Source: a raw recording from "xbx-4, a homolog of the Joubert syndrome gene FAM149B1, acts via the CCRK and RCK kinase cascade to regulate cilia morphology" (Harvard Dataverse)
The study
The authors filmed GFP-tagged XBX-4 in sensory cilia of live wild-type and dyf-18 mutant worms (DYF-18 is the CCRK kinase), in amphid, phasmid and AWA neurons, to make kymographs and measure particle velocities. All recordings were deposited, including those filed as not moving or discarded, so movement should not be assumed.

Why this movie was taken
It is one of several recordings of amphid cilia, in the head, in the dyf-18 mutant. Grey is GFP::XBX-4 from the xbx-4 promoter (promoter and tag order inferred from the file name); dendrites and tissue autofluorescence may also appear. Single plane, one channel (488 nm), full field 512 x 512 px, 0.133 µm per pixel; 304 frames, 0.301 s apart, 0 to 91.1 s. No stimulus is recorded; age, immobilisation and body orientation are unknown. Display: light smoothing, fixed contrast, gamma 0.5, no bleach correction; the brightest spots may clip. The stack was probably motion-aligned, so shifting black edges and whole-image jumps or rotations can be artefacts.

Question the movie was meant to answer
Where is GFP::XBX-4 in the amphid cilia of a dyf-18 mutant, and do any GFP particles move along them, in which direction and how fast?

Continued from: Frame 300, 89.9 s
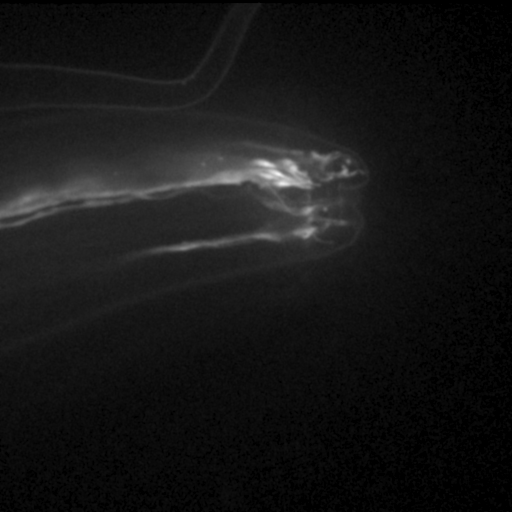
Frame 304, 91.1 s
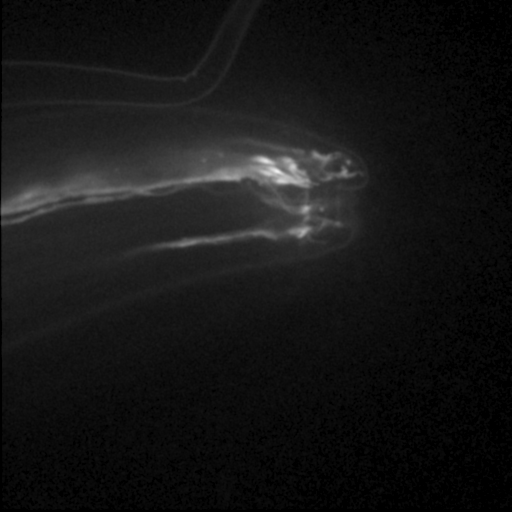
The amphid neurons end the recording with GFP::XBX-4 still in the dendrites, dense endings and anterior processes. A train at wild-type IFT speeds would advance about 0.6 to 1.6 µm in these 1.2 s, but I can follow no packet along any process.

The dimmer group's endings and their round spot draw back together by about 0.7 µm, and the nose cuticle around them moves back too. The brighter group's anterior processes draw back by about 0.3 µm and its dense endings by about 0.2 µm, while a structure outside this head does not retreat. Cuticle and neurons moving together indicates tissue movement, probably a slight bend or withdrawal of the nose, rather than retrograde transport. The same movement probably carries the hooked process and round spot out of focus, since both become less distinct.

Over 91 s, XBX-4 in this dyf-18 mutant looks resident or in balanced exchange, and no particle gives a direction or speed. Faint or crowded ciliary trains remain possible, and this movie alone cannot attribute the pattern to loss of DYF-18.

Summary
Amphid neurons send dendrites to the nose, where they build sensory cilia. In wild-type cilia, kinesin-II and OSM-3 drive IFT trains outward and dynein returns them. DYF-18 helps regulate this traffic and cilium length.

In this dyf-18 mutant, GFP::XBX-4 fills two dendrite bundles from the first frame. It is most concentrated in overlapping endings about 7 to 15 µm behind the nose tip, and it also appears in thinner, crooked processes farther forward. From 0 to 89.9 s these compartments keep their arrangement with no traveling packet. Their signal falls in parallel to about 63 to 65% of the start, which fits bleaching rather than XBX-4 moving between them. Small changes in the finest processes at 14.7 and 41.8 s come with a turn of the whole field by about 1° and are probably focal. By 91.1 s the dimmer group's endings draw back by about 0.7 µm along with nearby cuticle, which is tissue movement. XBX-4 therefore looks resident or in balanced exchange, by binding, diffusion or traffic too faint to see.

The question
The movie answers partly. It shows where XBX-4 lies: throughout the dendrites, strongly in their distal endings, probably swollen endings and proximal cilia, and more weakly in anterior processes that may be cilia. The 0.0 s frame shows this, and 26.5, 57.1, 69.8 and 91.1 s confirm it.

I saw no moving GFP particle, so I can give no direction or speed. Drift-corrected kymographs from every frame, along both dendrite bundles, strands of the endings and several anterior processes, show only stationary bands. Simulated trains one tenth as bright as the local signal would have stood out, at 0.8 µm/s or more in the processes tested and at 2 µm/s in the dendrites. That is not proof of immobility: dimmer trains, dense two-way traffic, diffusion and cilia hidden in the crowded endings remain possible. In two wild-type recordings the same method gave at most faint, slow streaks, so the lack of visible trains cannot be assigned to loss of DYF-18.

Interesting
1. The anterior processes are curled or hooked, most clearly at 0.0 and 57.1 s, and another dyf-18 recording also has curved ones. Cilia may be misshapen or misplaced without DYF-18, but these could be endings of other neurons. Confidence is low to moderate. Co-label the transition zone, axoneme and single amphid neurons, and compare wild type and rescued worms.

2. XBX-4 is denser in the endings than in the anterior processes throughout. One wild-type recording also has bright rod-like endings behind the nose, so this need not be a mutant trait. XBX-4 could be retained near the ciliary base, or the endings could simply be thicker and overlapping. The pattern is clear, its cause uncertain. Normalize to a soluble or membrane marker, then use FRAP to separate binding from exchange.

3. Thin processes curve from beneath the brighter endings toward the other group, and a linking strand persists throughout. They could be misdirected endings, or separate processes overlapping in projection. Confidence in a true connection is low. Confocal stacks with single-neuron labels, or electron microscopy, would tell.

